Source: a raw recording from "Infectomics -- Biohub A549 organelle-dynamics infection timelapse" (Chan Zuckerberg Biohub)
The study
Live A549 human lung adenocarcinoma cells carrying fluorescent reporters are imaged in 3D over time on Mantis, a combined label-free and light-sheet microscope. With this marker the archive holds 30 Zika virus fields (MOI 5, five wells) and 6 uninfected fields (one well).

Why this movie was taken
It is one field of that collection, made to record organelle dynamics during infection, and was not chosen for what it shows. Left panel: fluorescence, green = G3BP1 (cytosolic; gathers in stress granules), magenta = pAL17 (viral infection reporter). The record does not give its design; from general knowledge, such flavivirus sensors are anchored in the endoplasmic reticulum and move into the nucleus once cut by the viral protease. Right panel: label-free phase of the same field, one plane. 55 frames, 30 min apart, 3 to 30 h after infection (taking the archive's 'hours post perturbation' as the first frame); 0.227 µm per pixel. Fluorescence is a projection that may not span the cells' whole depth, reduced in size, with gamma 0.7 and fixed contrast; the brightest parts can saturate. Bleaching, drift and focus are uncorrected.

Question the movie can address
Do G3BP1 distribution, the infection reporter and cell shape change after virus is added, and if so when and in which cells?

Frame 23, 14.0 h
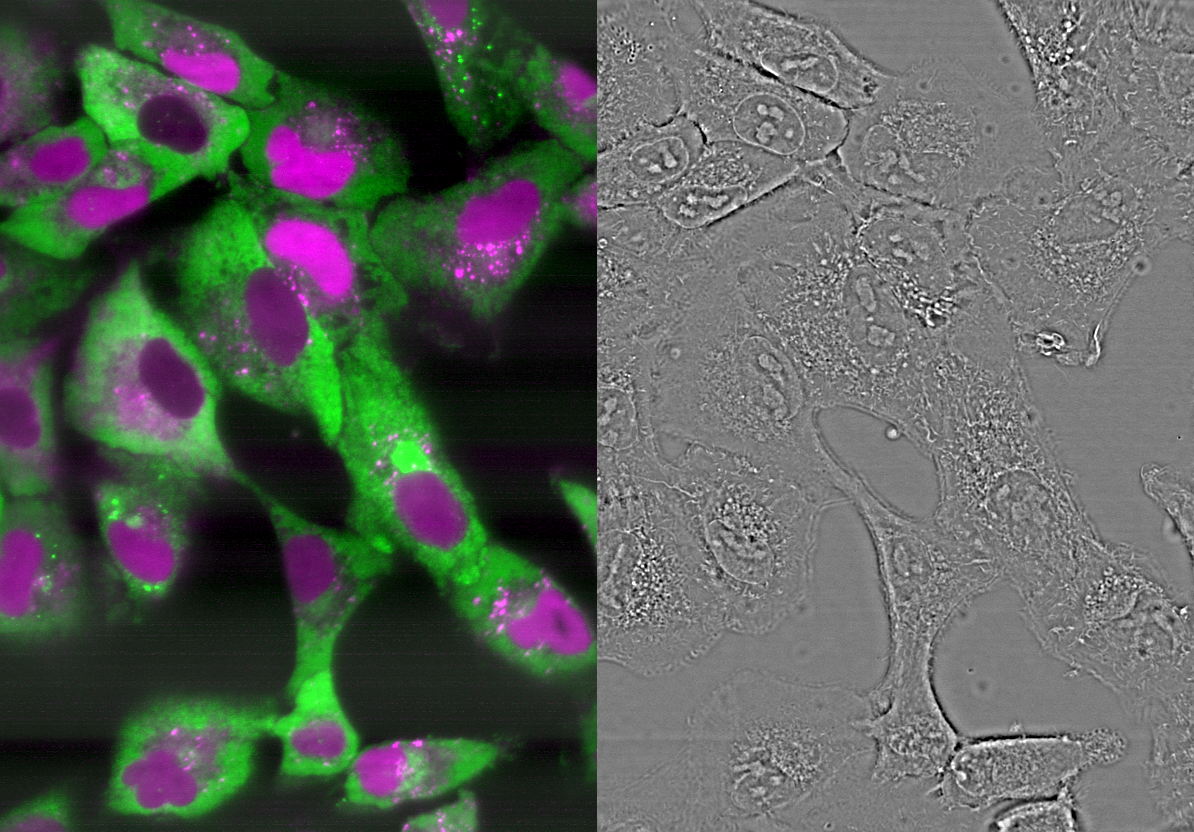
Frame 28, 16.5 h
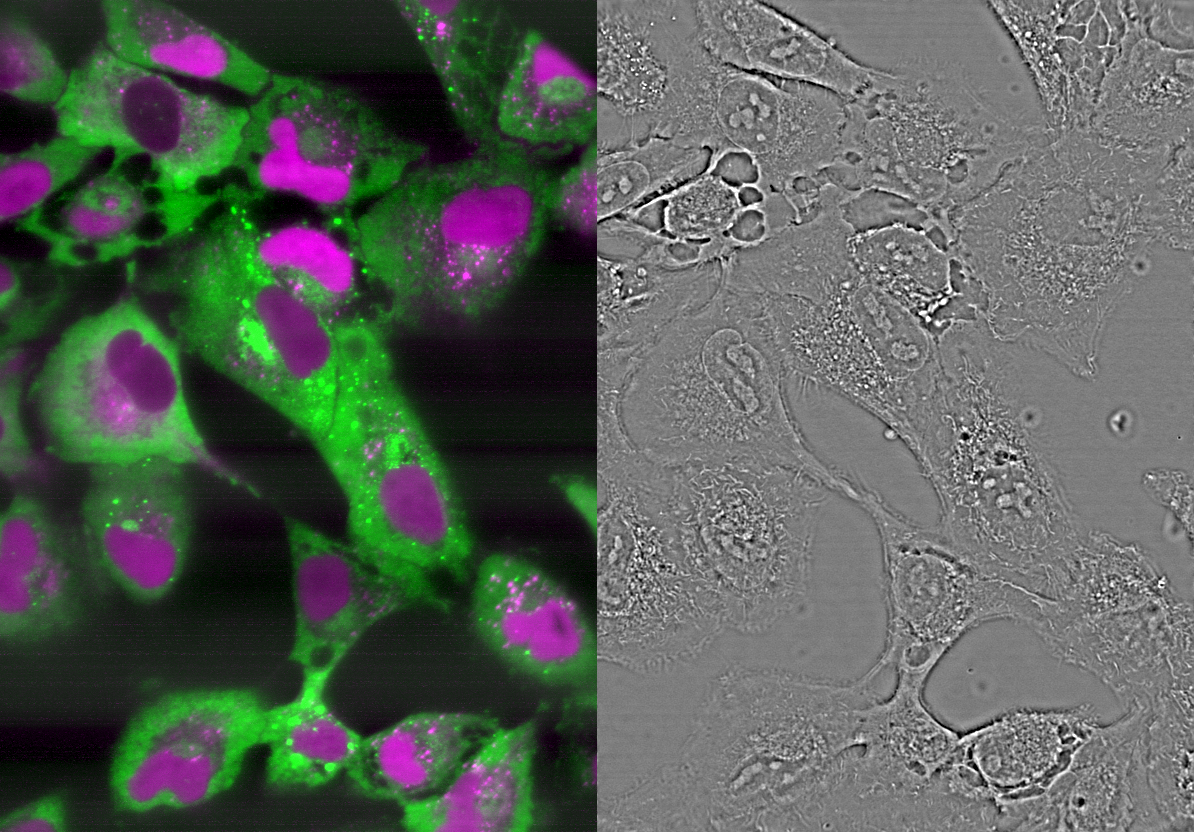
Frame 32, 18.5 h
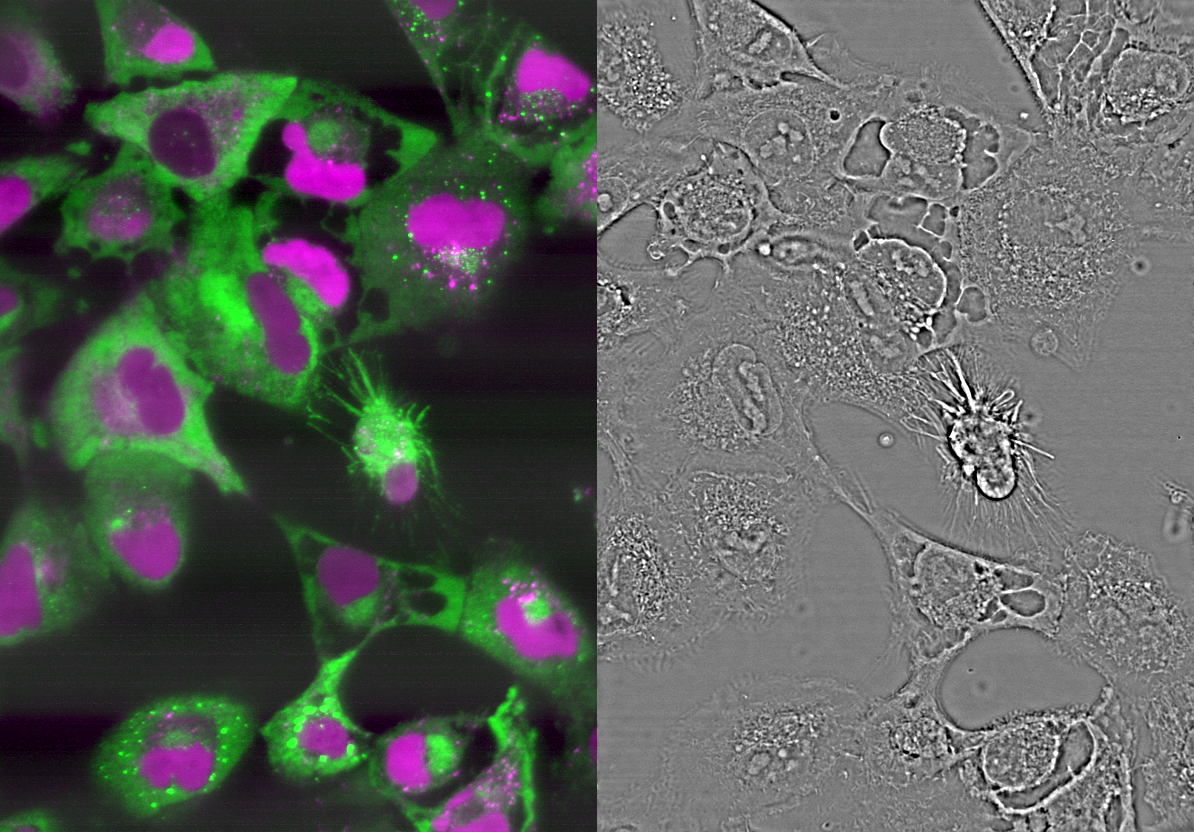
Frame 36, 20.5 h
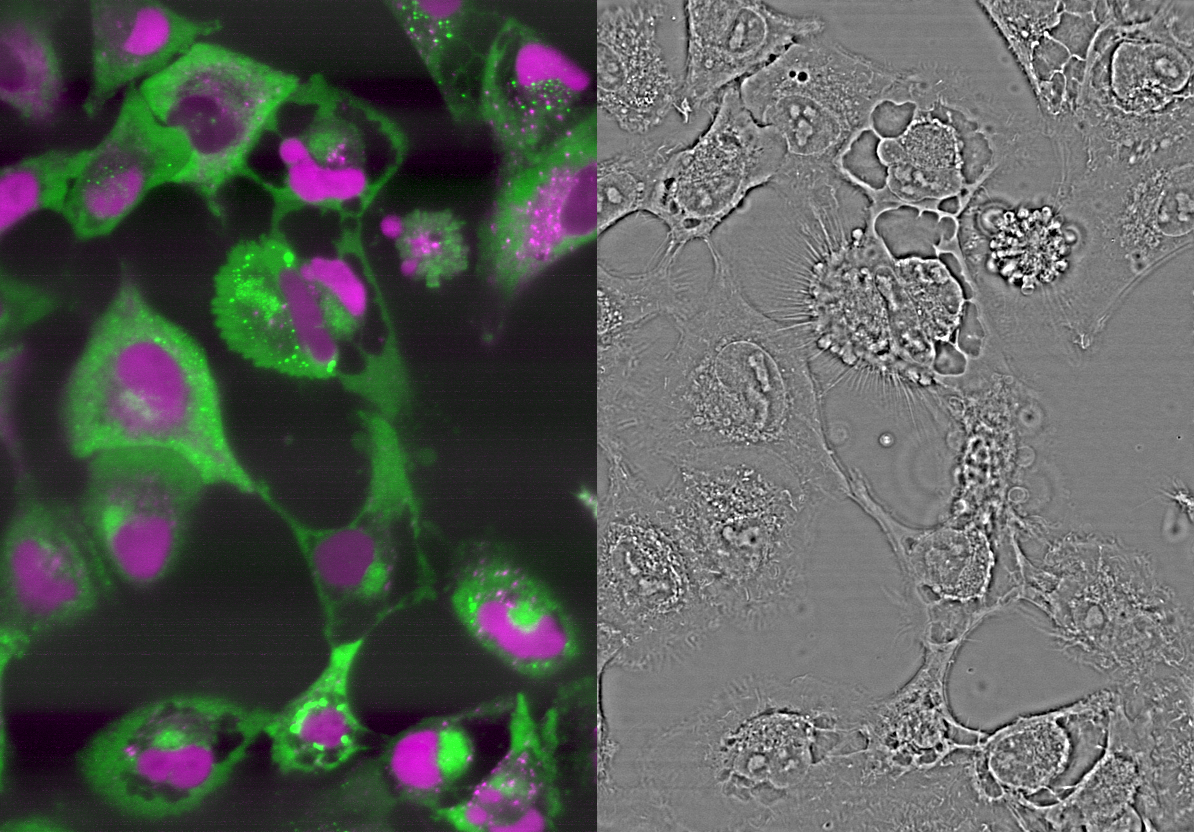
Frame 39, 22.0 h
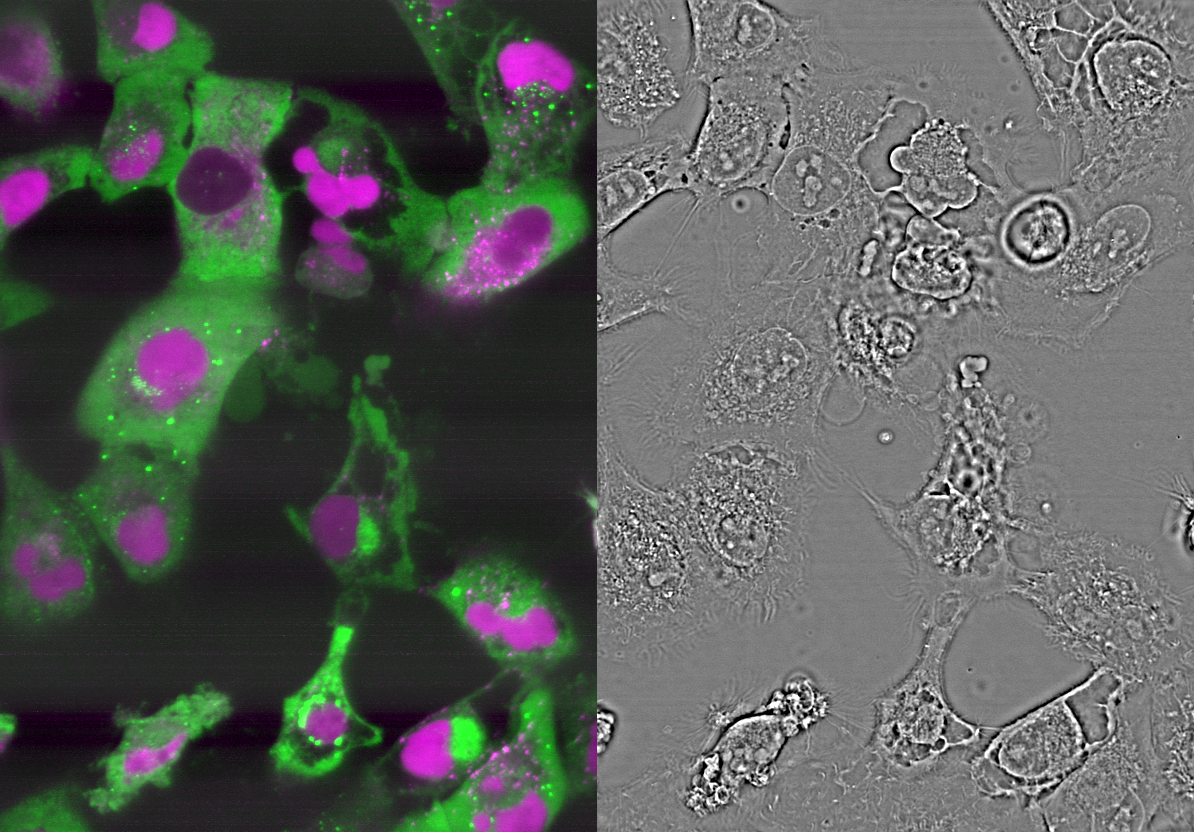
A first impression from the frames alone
G3BP1 takes over the juxtanuclear reporter zone before scattered granules appear. Seen: the zone beside the nucleus holds mainly reporter haze at 16-17.5 h, shows both signals at about 18.5-20.5 h, and is a lacy G3BP1 cluster with little reporter by 21.5 h. Nuclear reporter rises over the same period, and scattered round puncta follow at 20.5-21.5 h. Inference: protease may empty an ER-associated reporter pool where a replication compartment forms and recruits G3BP1, so G3BP1 recruitment there could precede classical granules. The lacy cluster and the round puncta later coexist, so they may be different assemblies.

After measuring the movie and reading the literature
G3BP1 gathers beside nuclei of Zika-infected cells
In 12 of 28 randomly sampled cells from Zika-exposed fields, and 0 of 25 from uninfected fields, the stress-granule protein G3BP1 formed a patch beside the nucleus; in the reported cell a faint build-up began about two hours before scattered granules, but that order held in only some other cells.

What the zone is cannot be tested here: there is no viral RNA, protease, ER or Golgi stain. The part of the claim that can be tested, selective loss of reporter from the zone, came out against it. In the target cell the reporter falls across the whole cytoplasm, and the ratio of zone to outer reporter rises from 1.9 at 16 h to 3.0 at 20.5 h while G3BP1 enters.

The rest of the sequence is partly there. Beside the nucleus, G3BP1 is 0.61-0.76 of outer cytosol at 16-17.5 h, reaches cytosolic level by 19 h, and becomes a lacy cluster at 20.5-21.5 h. No puncta are detected until 20.5 h. The haze therefore leads by about two hours, but it is modest: similar ratios occurred earlier in this cell, and the nucleus is changing shape, so projection geometry could account for the haze. The lacy cluster and round granules sharpen together.

The patch itself is not peculiar to this cell. In a masked random sample at 19 h, I scored a patch in 12 of 28 cells from four infected fields and 0 of 25 from two uninfected fields of one well; all 12 had reporter in the nucleus. Geometry would be expected in uninfected cells too, so it is unlikely to explain these. Three automatic counters did not give clean support: two failed to find visible patches and did not separate the conditions, and the third separated three of four infected fields.

Among 18 cells chosen because they had a patch, it came before granules in 7, formed with few or no granules in 3, appeared in the same 30-min frame in 7, and followed granules in 1. So the reported order is one of several, and the smooth granule-poor patches suggest that patch and granules are different assemblies in at least some cells.

The likeliest explanation is G3BP1 at the perinuclear replication compartment. The nearest paper, PMC6613768, found G3BP1 with dsRNA and in replication complexes in fixed Zika-infected Huh7 cells. PMC13288479 places Zika replication vesicles on one side of the nucleus in most A549 cells by 24 h. PMC10830107 disagrees: in RNase L-deficient A549 cells G3BP1 was not enriched in Zika replication organelles. An aggresome, or packed granules, remains possible.

The record has no paper. Left as new are the live timing against the reporter and granules, and the patches with few granules. Staining dsRNA, NS3, ER and PABPC1 in the same cells after live imaging would decide the identity.

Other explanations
1. Aggresome/MTOC protein cluster that collects G3BP1 without viral RNA (about 15%). For: one-sided, juxtanuclear, dents nuclei; aggresome formation is reported in Zika-infected A549. Against: not separable here, as that study places replication vesicles in the same structure.
2. Packed ordinary stress granules or RNase L-dependent bodies (about 15%). For: lacy patches in target, F, Q, R and S look like packed small granules and appear with round ones; 4 of the 12 masked positives (3, 15, 39, 76) were of this type. Against: in P, V, W, X and H the patch is large, smooth and forms with few or no granules.
3. Geometry in a projection: thicker cytoplasm, nuclear reshaping, organelles moving apart (about 10% overall, more for the target's haze at 18-20 h, which only reaches cytosolic level while the nucleus is indenting and turning). Against for later patches: contrast about 2 and 0 of 25 control cells.
4. Bleed-through of reporter into green: unlikely; reporter-bright nuclei and spots stay dark in green.

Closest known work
NEAREST: PMC6613768 (opened, passages): fixed Zika-infected Huh7 at one day; G3BP1 strongly colocalises with dsRNA, partly with NS5 and E, and is in isolated replication complexes. Same: G3BP1 at viral sites. Left as new: live timing against reporter and granules, in A549.
PMC13288479 (opened, passages): Zika and West Nile replication vesicles and ER cluster on one side of the nucleus at the MTOC in A549, about 80% of Zika-infected cells at 24 h. Same position and cell line; G3BP1 appears as a stress-granule marker in West Nile-infected cells, and the passages read do not report it in the cluster.
PMC10754076 (opened, passages): live ER clusters converge into a perinuclear main replication compartment in Zika-infected HeLa; no G3BP1 in the passages returned.
PMC10830107 (opened): RNase L-knockout A549, 24 h; 10% of Zika-infected cells have canonical granules and G3BP1 is NOT enriched in replication organelles. Conflicts with the best explanation.
PMC12282152 (abstract only): an arterivirus recruits G3BP1 to replication sites without stress granules.
PMC5531678 (abstract only): Zika inhibits stress-granule assembly. PMC9640912 and PMC5850402 (abstracts only): live fluorescent reporters of flavivirus infection.

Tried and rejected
Three automatic field-wide patch counts. The first two did not separate infected from control and visibly missed obvious patches: a check flagged a patch in 27 of 103 and 17 of 57 nuclear-high control nuclei, no fewer than in infected fields (34 of 118, 16 of 123, 54 of 201, 39 of 195). They failed their positive control, so they are not evidence either way, but they do not support the claim. The third (contrast above 1.6) gave 116, 104, 134, 46 in infected fields and 35, 45 in controls; it also fires on cell edges, and field D5 (46) does not exceed control. The masked score replaced them; its limits are that granules can betray infection, I had seen the movies before, and 27 of 80 crops (20 infected, 7 control) were excluded as not centred on a nucleus.
Puncta detector: 71-276 per infected frame against 7-38 in controls over frames 22-52. Interpolated seeds in a check drift off several cells (V, E, parts of S and U), so order was scored by eye from frame-by-frame montages; that scoring is not blinded. Puncta counts in a check include neighbours and were replaced by a check. Well B5 was not opened.

